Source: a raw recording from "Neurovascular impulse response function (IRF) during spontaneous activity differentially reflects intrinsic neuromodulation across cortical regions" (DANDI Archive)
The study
The authors use widefield imaging through cranial windows in awake, head-fixed mice to relate spontaneous population neuronal activity to haemoglobin changes and to release of norepinephrine or acetylcholine, while tracking pupil, whisking and body movement as arousal measures.

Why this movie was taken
It is one of many resting-state recordings, not chosen for what it shows; no stimulus or drug is stated. Female Thy1-jRGECO1a mouse with a GRAB-ACh sensor; windows over both hemispheres, anterior up (the picture may be rotated or mirrored). Left: neuronal calcium (jRGECO1a, -4.7 to +15.5% dF/F). Middle: acetylcholine (GRAB-ACh, -3.0 to +7.4%). Right: total haemoglobin (-2.6 to +3.1 uM; dilating vessels brighten). All show the same field as change from each pixel's clip median, brighter is more. Single cells are not resolved. The clip covers 54 s in 181 frames, 0.3 s apart; in the middle and right panels every second frame is interpolated. Fluorescence was corrected for haemoglobin absorption, but vessel artefacts can remain; motion and bleaching were not corrected. No spatial scale. Recorded pupil diameter was largest at 14-18 s (36% of eye diameter; recording median 25); body movement was intermittent throughout, with a 2 s mean of 13.9 mV at 12-14 s (median 5.7).

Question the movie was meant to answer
How do spontaneous calcium, acetylcholine and blood volume vary across the cortex and over time, and does their relation depend on arousal?

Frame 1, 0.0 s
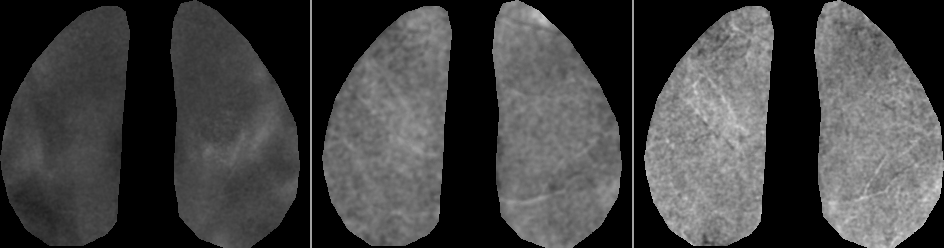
The system is the dorsal cortex of an awake mouse. Thy1-driven jRGECO1a reports calcium mainly in pyramidal neurons, pooled over many cells and their neuropil. GRAB-ACh reports extracellular acetylcholine, supplied largely by basal forebrain axons whose firing is known to rise with arousal and movement. Active neurons, glia and neuromodulators relax or constrict arterioles, so total haemoglobin usually follows neural activity with a lag of about a second or more. With no stimulus, the recording asks how far local spiking and brain-wide arousal each account for spontaneous changes in blood volume.

At this moment the cortex is fairly quiet. Calcium sits near its clip median over most of both hemispheres, with modestly higher activity in a middle-to-lateral band of one hemisphere, probably somatosensory cortex, and a fainter lateral counterpart in the other. Acetylcholine appears mildly and diffusely above its median; that may be residual cholinergic tone, but uncorrected bleaching would also raise early frames. Blood volume is also slightly raised over much of the cortex, with some vessels standing out, perhaps left over from activity before the clip. The vessel-shaped lines in the acetylcholine signal are more likely residual haemoglobin or motion effects than transmitter release.

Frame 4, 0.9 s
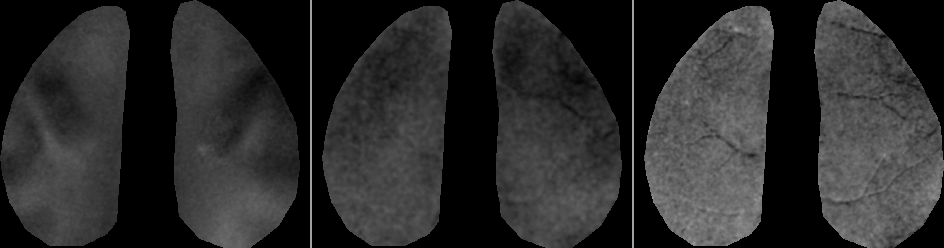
Pyramidal neurons in matching parts of both hemispheres fall quiet together and partly recover within about half a second. Calcium first drops in anterolateral cortex. By 0.6 s the trough has spread medially over frontal and probably somatosensory cortex, while small lateral patches stay active. By 0.9 s much of the cortex has rebounded, leaving narrow oblique bands of low activity beside more active ones. This mirror symmetry and speed suggest a down-state-like pause coordinated by callosal and thalamocortical connections, as known in quiet wakefulness.

Acetylcholine falls together with calcium by 0.6 s, most strongly in frontal cortex, where it drops by more than 2%. Its value at 0.9 s is interpolated, so whether it follows the calcium rebound cannot be told yet. Basal forebrain release has probably waned, with esterase clearance and sensor unbinding setting the pace; the fast, regional fall makes bleaching a poor explanation for most of the earlier elevation. Blood volume falls by about 0.7 uM within the same 0.6 s and several vessels darken. That is too fast and widespread for constriction caused by the calcium trough, so displacement or shifting venous blood is likelier. Matching dark vessels in the acetylcholine signal suggest residual haemoglobin or motion effects.

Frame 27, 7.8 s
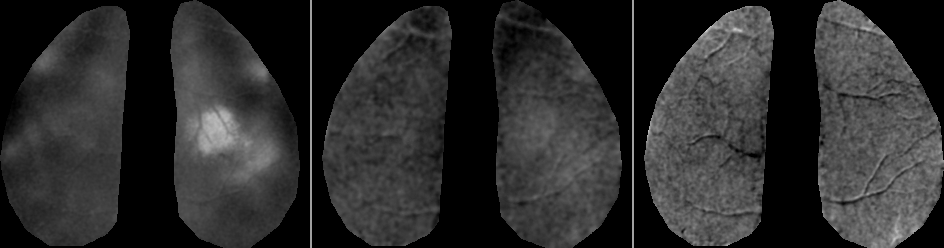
Pyramidal neurons in a sharply bordered central patch of one hemisphere fire strongly together by 7.8 s, along with a weaker patch posterolateral to it. The site is probably limb somatosensory-motor cortex, and the second may be barrel or trunk cortex. The same areas had already burst on both sides at 2.7-3.3 s and again at 5.7 s, when the other hemisphere's patch fired harder, in a small spot (about 5% averaged over the patch against 3%). Both were quiet at 6.6 s. The burst at 7.8 s is instead almost one-sided (about 4.5% against 0.2%), which fits command or feedback from a contralateral limb better than global arousal. Recorded body movement averages near its resting level at 6-8 s, so any such movement was small. Vessels show paired light and dark edges at both 3.3 and 7.8 s, suggesting some brain displacement.

Elsewhere calcium keeps fluctuating, largely symmetrically, including posterior troughs at 3.3 and 6.6 s. Acetylcholine rises frontally at 1.8 s, slightly and broadly at 3.0 s, and briefly in frontal cortex at 6.0 s, each time falling back; its faint rise beside the active patch could be local release or optical crosstalk. Blood volume shows no matching local increase yet, as expected from the vascular delay.

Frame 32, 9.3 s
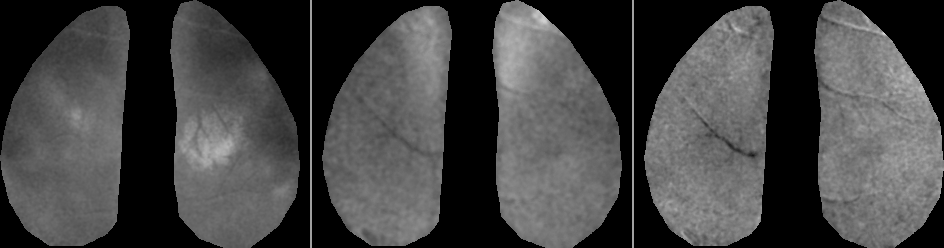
Basal forebrain cholinergic axons probably discharge as a burst here: acetylcholine rises across both hemispheres between 7.8 and 8.4 s, most strongly in anteromedial frontal cortex, and stays high through 9.3 s. Calcium falls almost cortex-wide at 8.7 s and is still only slightly raised at 9.0 s, while acetylcholine persists, so calcium crosstalk cannot explain the sustained signal. Its smooth, bilateral pattern also argues against a vessel artefact, although a dark vessel still contaminates it.

The limb-area patch weakens by 8.1 s, then blends into a brief, broader rise at 8.4 s. By 8.7 s its core is slightly below its surroundings, perhaps through local inhibition or adaptation. At 9.3 s the patch fires again, now strongest at its posterior border, with a small, weaker focus in the other hemisphere and a calcium rise over nearly the whole cortex. A repeated limb movement with wider arousal is plausible, though recorded movement in this period is only slightly above rest.

Total haemoglobin rises diffusely, by roughly 0.8 uM over 1.2 s to 9.0 s, without a focal response at the patch about 1.5 s after its first burst. Many vessel edges fade, suggesting that the brain has shifted back toward its usual position.

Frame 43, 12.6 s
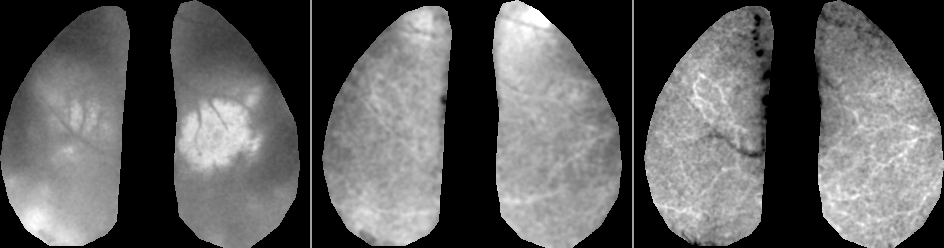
Limb sensorimotor neurons in both hemispheres burst together by 11.7 s and strengthen by 12.0 s, after about a second of widespread low calcium (10.2-11.1 s), and calcium also rises over the rest of the cortex. The recorded rise in movement from 12 s makes vigorous limb or whole-body movement a likely cause. The previously dominant patch fires most strongly and remains active at 12.6 s, while its partner fades and posterolateral, possibly visual, cortex on the partner's side becomes active. The one-limb reading of the 7.8 s burst therefore does not extend to this one, although the bias persists.

Acetylcholine wanes to 10.8 s, lifts in frontal cortex by 11.4 s just before the limb burst, then rises frontally at 12.0 s and almost cortex-wide by 12.6 s. This suggests renewed basal forebrain discharge with arousal, rather than release confined to the active patches.

Blood volume rises diffusely to 10.2 s, perhaps a delayed response to the 8.4-9.3 s activity, then falls steadily, already low by 11.4 s. At 12.0 s it is lowest along large vessels that converge on the midline. Their smooth darkening, without paired edges, fits veins emptying during movement, though displacement may contribute. Tissue blood volume then recovers by nearly 2 uM within 0.6 s, and fine vessels brighten across both hemispheres at 12.6 s, possibly early dilation; matching lines in acetylcholine make motion an alternative.

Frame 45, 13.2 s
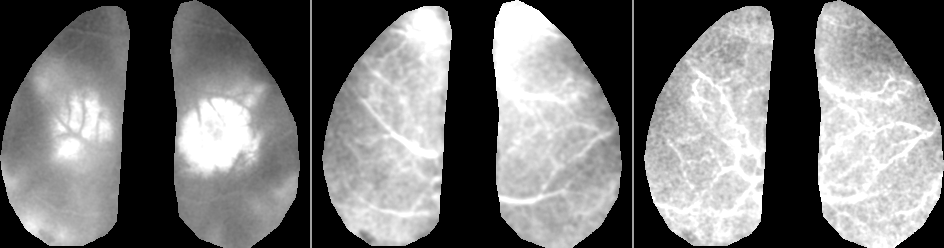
Sustained movement probably keeps driving limb sensorimotor cortex on both sides. Pyramidal neurons in the dominant patch fire harder through 13.2 s, reaching at least 15%, and the partner patch recovers from its fading at 12.6 s, while posterolateral activity on the partner's side holds. Calcium also rises over lateral, posterior and frontal cortex, so a broad activation accompanies the limb peaks.

Acetylcholine climbs steeply in anteromedial frontal cortex of both hemispheres, to about 7%, and to about 5% elsewhere. Frontal calcium rises by only about 4%, far less than in the limb patches, so acetylcholine is not distributed in proportion to calcium. Continuing basal forebrain discharge fits better than crosstalk, although a small contribution from local activity cannot be excluded.

Blood volume now rises along branching vessels in both hemispheres, about 1.5 s after the burst began, and the darkened parasagittal vessels refill. The coherent brightening, without obvious paired dark edges, makes dilation likelier than it seemed at 12.6 s, though motion may contribute. Its reach beyond the limb patches suggests an arousal-related component; part of one frontal region lags. Bright vessels in the acetylcholine signal probably reflect imperfect haemoglobin correction, not release.

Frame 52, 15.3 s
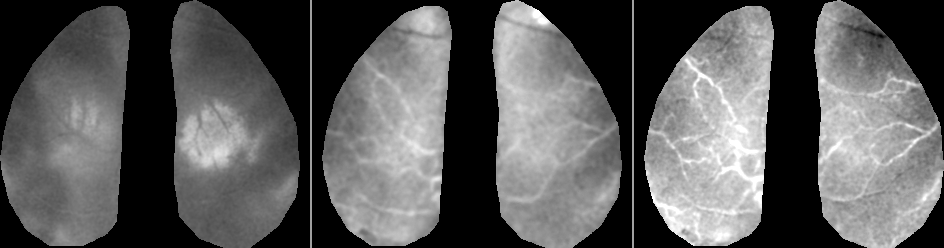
Limb sensorimotor neurons on both sides are near their peak at 13.5-13.8 s, now almost equally strong, then drop sharply by 14.4 s, probably as the vigorous movement eases. A weaker burst at 14.7 s returns in both patches, more in the dominant one; in the partner it is brightest anteromedially, suggesting uneven drive to separate limb or body representations. Firing then falls by 15.0 s, but both areas are still clearly above their medians at 15.3 s (about 8% and 6.5%) while the surrounding cortex quiets.

Acetylcholine declines smoothly from its frontal peak through the samples at 13.8, 14.4 and 15.0 s, so basal forebrain release has probably waned; the 14.7 s rebound falls between samples. This decline begins as pupil diameter enters its largest period. In other mice cholinergic axon activity also precedes pupil dilation (PMC5105162). Both limb patches keep about 1% more acetylcholine than their surroundings, which may be local release, optical crosstalk or imperfect correction for blood.

Branching vessels stay bright or strengthen as calcium falls, favouring delayed arteriolar dilation over motion alone. By 14.4-15.0 s blood volume is also about 0.5 uM higher in both limb patches than around them, as expected of local neurovascular coupling roughly two to three seconds after the burst began. Frontal blood volume instead drops around 14.4 s, recovering incompletely in the dominant-patch hemisphere. Smooth dark vessels appearing then may be emptying veins or displacement; the frontal one also contaminates acetylcholine.

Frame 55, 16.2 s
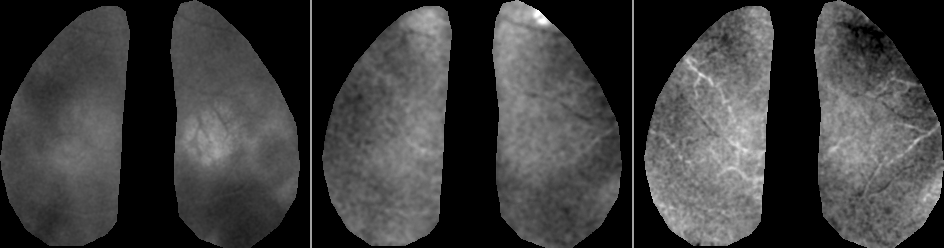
Limb sensorimotor neurons in the dominant patch burst again at 15.6 s, hold through 15.9 s, then fall steeply by 16.2 s. Firing probably dropped faster still, since indicator decay slows the apparent fall. The partner patch joins less strongly, mainly anteromedially, and fades at the same time. At 15.9 s calcium also lifts across frontal cortex on both sides, so the end of the burst includes a wider activation. By 16.2 s posterior cortex on the dominant side drops below its surroundings. Separate limb movements with a shared pause are plausible.

Acetylcholine keeps declining through this burst, especially laterally and posteriorly, with more left medially and frontally. Basal forebrain release therefore appears uncoupled from local limb-area firing. Acetylcholine falls while the pupil is in its largest period, so pupil size is not a moment-to-moment readout of it here.

Branching vessels fade as dilation from the earlier activity probably subsides, but both limb areas keep about 0.5 uM more blood than their surroundings. Frontal blood volume, partly recovered at 15.6 s, falls again by more than 1 uM within 0.6 s. That is fast for constriction alone; venous emptying or displacement is likelier, and dark vessels that also appear in acetylcholine support this.

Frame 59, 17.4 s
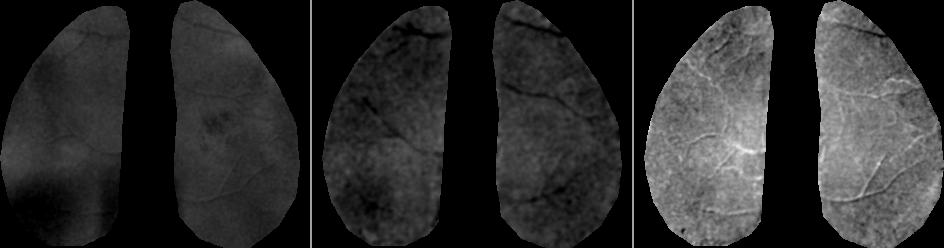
Limb sensorimotor neurons in the dominant patch wind down: calcium fades through 16.8 s and sits below its surroundings by 17.1-17.4 s, as drive ends and recorded movement averages at rest. Posterior, probably visual, cortex pauses first on that side and recovers by 17.1 s, while its partner falls silent from 16.5 s and the trough spreads medially. This staggered order suggests local suppression rather than one shared down-state.

Acetylcholine falls steadily across both hemispheres and loses its frontal excess, consistent with reduced basal forebrain release and clearance while the pupil is still in its largest period. Small posterior dips match the calcium troughs in place and time, so optical crosstalk or local release could contribute.

Blood volume changes little over most of the cortex; the clear change is rapid frontal refilling in the dominant-patch hemisphere, by about 0.7 uM within 0.6 s, which again fits refilling veins or a return from displacement better than relaxing arterioles. Relief-like vessel edges at 17.4 s indicate motion, and vessels dark for acetylcholine but bright for haemoglobin suggest undercorrected absorption.

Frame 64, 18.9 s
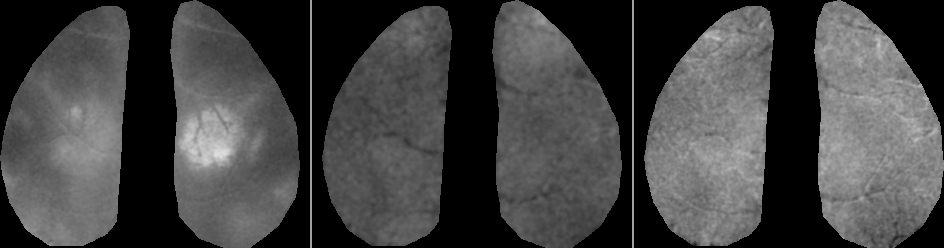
Limb sensorimotor neurons fire again after more than a second of quiet, as recorded movement rises again (mean 13.0 mV in this 2 s period). The dominant patch stays below its surroundings through 18.6 s, then bursts strongly at 18.9 s, within 0.3 s. The partner patch joins more weakly, with small lateral foci and a cortex-wide calcium rise, so a new limb or whole-body movement with wider arousal is likely. Thin dark lines across the active patch are probably vessels shadowing the neurons below. Because calcium is measured against each pixel's median, a frequently active patch can look low simply at rest, so inhibition or adaptation is not required to explain its low state before the burst.

Posterior cortex on the partner's side recovers by 18.0 s. Acetylcholine is already higher across both hemispheres by 18.6 s, a sampled time before the limb burst, suggesting that some basal forebrain discharge precedes it. Acetylcholine at 18.9 s is interpolated and highest frontally in the dominant-patch hemisphere, so the exact course of the frontal rise is uncertain.

Blood volume recovers slightly and evens out as vessel edges fade, consistent with reduced displacement; it is too early for a response to this burst.

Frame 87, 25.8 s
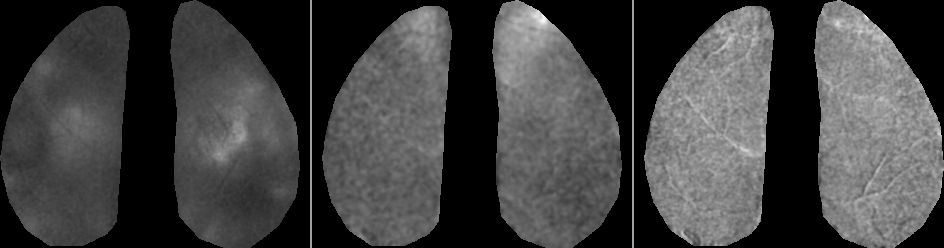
The animal probably passes through a calm spell, with recorded movement near rest at 20-24 s, then moves again. Limb sensorimotor neurons in the dominant patch fade by 20.7 s and sit at or below their surroundings from 21.0 to 22.5 s, with modest bilateral firing at 22.8 and 23.7 s. Meanwhile, frontal and lateral cortex are active in near-mirror patterns at 22.2-23.1 s, and discrete lateral foci, possibly barrel cortex, at 24.6 s. This suggests callosally coordinated spontaneous activity, though whisking is possible. Both limb patches then burst at 25.2 s, the dominant one harder, as movement resumes (mean 13.4 mV at 24-26 s). By 25.8 s firing remains mainly along the dominant patch's lateral and posterior border, with a weaker partner.

Acetylcholine peaks frontally at 19.2 s, falls to a low at 21.6 s, rises modestly in frontal cortex at 22.8-24.0 s, dips at 24.6 s, then jumps cortex-wide with the 25.2 s burst, consistent with renewed basal forebrain discharge.

Blood volume rises around both limb areas at 19.8 s, a plausible delayed response to the 18.9 s burst; frontal cortex follows, peaking at 24.0 s after its own firing. At 25.2 s blood volume drops everywhere by nearly 1 uM, darkest along vessels converging on the midline, and recovers by 25.8 s. This is too quick for arterioles and fits venous emptying during movement, with some displacement. One blood-rich vessel switches from dark to bright for acetylcholine between 22.2 and 24.6 s, so simple undercorrection cannot explain it.

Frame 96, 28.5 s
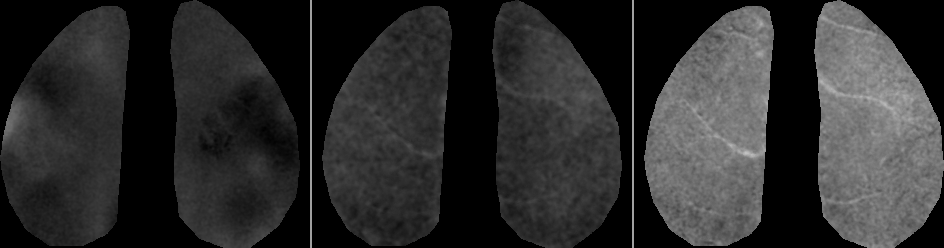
Limb sensorimotor neurons in the dominant patch stop firing, then give one more brief burst, probably with another movement. The patch fades by 26.4 s. At 27.0 s calcium falls very low in its core and across anterolateral cortex of that hemisphere, while a lateral, possibly barrel, focus in the other stays active. At 27.3 s the picture reverses: frontal and lateral neurons of the dominant-patch hemisphere fire strongly, with almost no mirror partner, while the other hemisphere's lateral cortex falls low. This pause and rebound are one-sided, so neither a global arousal change nor simple callosal synchrony explains them, although displacement may deepen the 27.0 s low because vessel edges turn relief-like. At 27.6 s both limb patches fire with bilateral lateral foci and a cortex-wide rise. By 28.2 s they are quiet again, and at 28.5 s calcium is low laterally while the partner side's lateral focus re-emerges.

Acetylcholine falls to 27.0 s, jumps cortex-wide with a frontal peak at 27.6 s, and is low again by 28.2 s. Its frontal pattern fits a cholinergic burst, but this return is fast, and blood volume dips and recovers in mirror image. Uncorrected absorption or movement probably inflates the acetylcholine swing. The blood-volume reversal is likewise too fast for arteriolar dilation alone, so displacement or venous emptying probably contributes.

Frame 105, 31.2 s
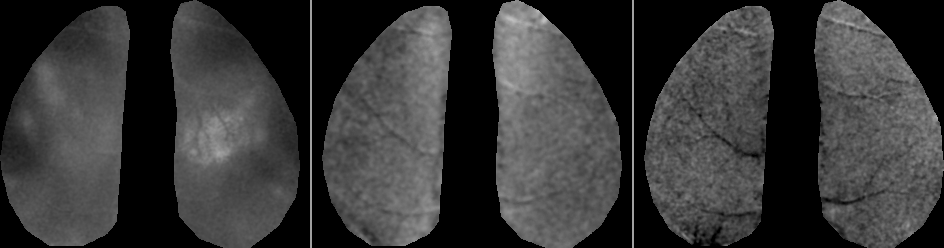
Lateral, probably barrel or face, cortex and limb sensorimotor cortex fire sometimes together and sometimes apart. At 29.1 s the dominant-patch hemisphere fires alone: a strong lateral focus, frontal cortex and the limb patch rise together, while the other hemisphere changes little. By 29.4 s this has collapsed to a small focus in the limb patch. Calcium falls by 30.0-30.3 s, leaving the patch and lateral cortex low. Lateral neurons on the same side burst again at 30.6 s, with a weaker mirror partner, while the limb core stays quiet. By 31.2 s the lateral focus has faded and both limb patches fire, the dominant one harder. Distinct whisker or face and limb events are plausible.

Acetylcholine rises twice, at 29.4 and 31.2 s, strongest in anteromedial frontal cortex. The first follows the one-sided burst, the second accompanies the limb burst, and it stays low at the 30.6 s lateral burst. Basal forebrain discharge with movement or arousal is plausible. The first jump occurs without a comparable fall in blood volume, so the absorption explanation offered at 27.6 s cannot cover all of these swings.

Blood volume drops at 31.2 s, especially in vessels and the partner hemisphere, again favouring displacement or venous emptying over slow constriction.

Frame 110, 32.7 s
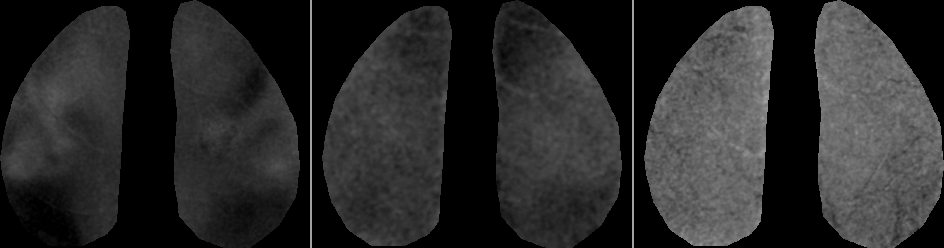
Limb sensorimotor neurons end their burst, and activity shifts to lateral, probably barrel or face, cortex as arousal seems to wane. The dominant patch fades by 31.8 s, apart from a small transient focus at 32.1 s. Lateral neurons then fire at 32.4 s, more strongly on the dominant side. By 32.7 s this activity extends medially in the partner hemisphere, while posterior, probably visual, cortex is low bilaterally. Recorded whisking and body movement average low at 32-34 s, so this lateral activity is more likely spontaneous than driven by vigorous whisking.

Acetylcholine falls quickly to 31.8 s, then more slowly; frontal cortex goes from highest to lowest, especially in the dominant-patch hemisphere. Basal forebrain release has probably waned. The first fall mirrors a blood-volume rise, so absorption may exaggerate it, but the frontal low deepens as blood volume recedes, which undercorrection alone does not explain.

The partner hemisphere's parasagittal vessel swings from dark to bright within 0.6 s, favouring venous refilling or displacement. Relief-like edges at 32.4 s support movement of the brain; delayed dilation may add to the broader rise.

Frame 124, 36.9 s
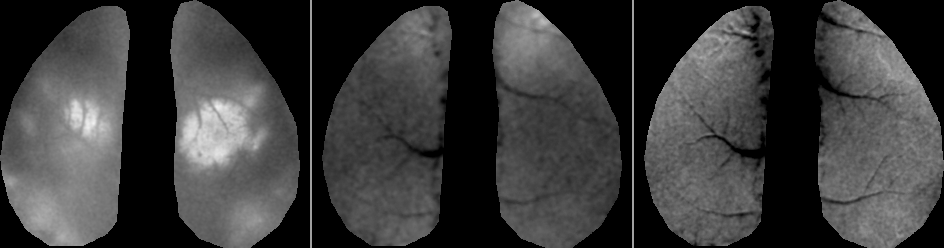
Limb sensorimotor neurons on both sides fire together by 36.9 s, as recorded movement rises from rest (mean 5.3 to 9.0 mV). The dominant patch, low since 33.3 s, begins to rise at 36.6 s and lights up by 36.9 s with its partner and posterior, possibly visual, foci, and calcium rises cortex-wide. Before that, lateral and posterolateral neurons fire in near-mirror patterns at 33.3 s, then moderate frontal activity follows.

Acetylcholine rises in frontal cortex of both hemispheres by 34.8 s, while the animal is at rest, falls back by 36.0 s, then rises again frontally by 36.6 s. Basal forebrain discharge can therefore occur without a limb burst or recorded movement. The intensely firing patch shows no matching acetylcholine rise at 36.9 s, but this value is interpolated, so it tests local release or crosstalk only weakly.

Blood volume rises to 34.2 s and then holds, plausibly a delayed dilation after lateral and frontal activity. At 36.6 s it falls by about 1 uM, most along large vessels and their branches converging on the midline, while limb calcium is only starting to climb. Their smooth darkening, deeper than in surrounding tissue, suggests veins emptying as body muscles tense; in other work even small movements raise intracranial pressure (PMC8802326). Displacement may contribute.

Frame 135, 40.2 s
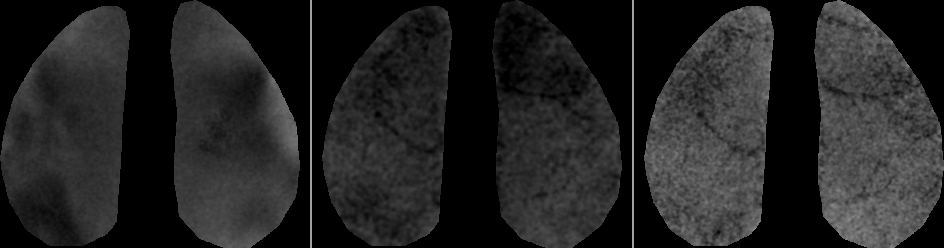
The movement probably pauses, is followed by one smaller limb event, then arousal wanes. By 37.5 s pyramidal neurons are quiet across both hemispheres. By 38.1 s the dominant limb patch fires again over a smaller area and stays active at 38.4 s, while the partner's rise is weaker and more diffuse, so the two sides are driven unequally. From 39.0 s the patch core sits below its surroundings and calcium falls widely by 39.3-39.6 s, with small lateral, probably barrel or face, foci. By 40.2 s activity lies along the dominant hemisphere's anterolateral edge.

Acetylcholine comes in two frontal pulses, at 37.2 s just after the strong burst and at 38.4 s with the smaller one, falling nearly to baseline between them at 37.8 s. It then falls to its lowest frontally by 40.2 s. Paired basal forebrain discharges that follow each event, each clearing over about a second, fit these samples.

The midline vessels refill mostly by 37.2 s and fully by 37.8 s, favouring venous refilling or displacement. Blood volume then stays near its median to 39.6 s, with no clear focus at the patch. Its widespread fall by 40.2 s accompanies falling acetylcholine, so undercorrected absorption, which would oppose this, cannot explain the low.

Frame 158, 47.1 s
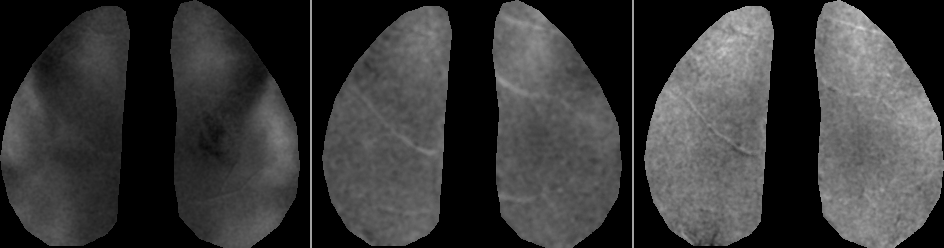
The animal probably makes one more small limb movement, then enters a quiet stretch in which lateral, possibly barrel or face, cortex dominates. Limb sensorimotor neurons on both sides fire at 40.8 s, for once about equally (2.6% each), and fade by 41.1 s; afterwards the dominant core stays mostly at or below its surroundings. Recorded movement and whisking are low at 42-46 s, yet pyramidal neurons in a lateral patch of the partner hemisphere fire strongly at 42.6 s, with a smaller anterolateral focus opposite. Lateral cortex falls low on both sides by 43.8 s. At 46.8 s a strong lateral focus fires in the dominant hemisphere, with frontal activity, and by 47.1 s lateral bands are active on both sides. Strong lateral events therefore also occur at rest, so spontaneous activity is as plausible as whisking.

Acetylcholine rises briefly at 40.8 s with the limb burst, is low frontally at 42.0-45.0 s, recovers partly by 45.6 s and dips again by 46.8 s. The higher value at 47.1 s is interpolated, so a renewed cholinergic discharge is under way but its start cannot be placed.

Blood volume swings up at 41.4 s and down by 42.6 s, with relief-like vessels around then, favouring displacement. Its rise by 43.8 s is plausibly delayed dilation after the lateral firing, but brain shift could also contribute.

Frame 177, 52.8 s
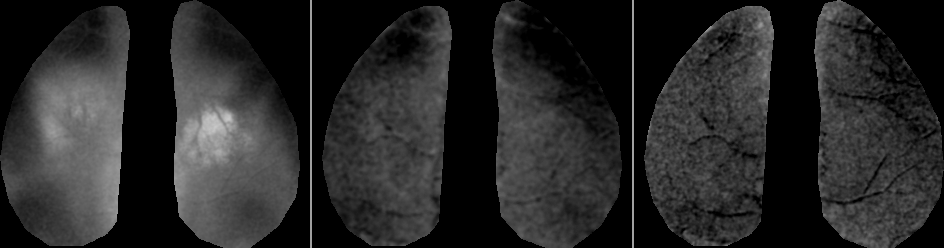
Limb sensorimotor neurons fire repeatedly, with different acetylcholine states, so arousal-linked release and limb activity are not locked together. Both patches burst at 47.4 s, at 48.6-48.9 s and at 50.4 s, the dominant one more strongly each time, which suggests a run of separate movements. Calcium falls widely by 51.9-52.2 s, lowest in frontal cortex. By 52.8 s both limb areas burst again amid broad activity, but frontal calcium stays low.

Acetylcholine jumps with the first two bursts, reaching about 4-5% in frontal cortex at 47.4 s and about 3% at 48.6 s, and rises less at 50.4 s, falling between bursts within 0.6-1.2 s. At 52.8 s it is instead low throughout and lowest in frontal cortex, so this burst comes without a cholinergic rise so far.

Blood volume is raised at 48.0-49.2 s, plausibly delayed dilation after the first bursts. It drops at 50.4 s, deepest along large vessels running to the midline, recovers by 51.0 s, then falls by more than 2 uM between 51.6 and 52.8 s in tissue and vessels. These reversals are too abrupt for constriction alone; venous emptying or displacement is likelier. Undercorrected absorption would raise acetylcholine as blood falls, so it cannot explain the frontal low, although overcorrection or movement could exaggerate it.

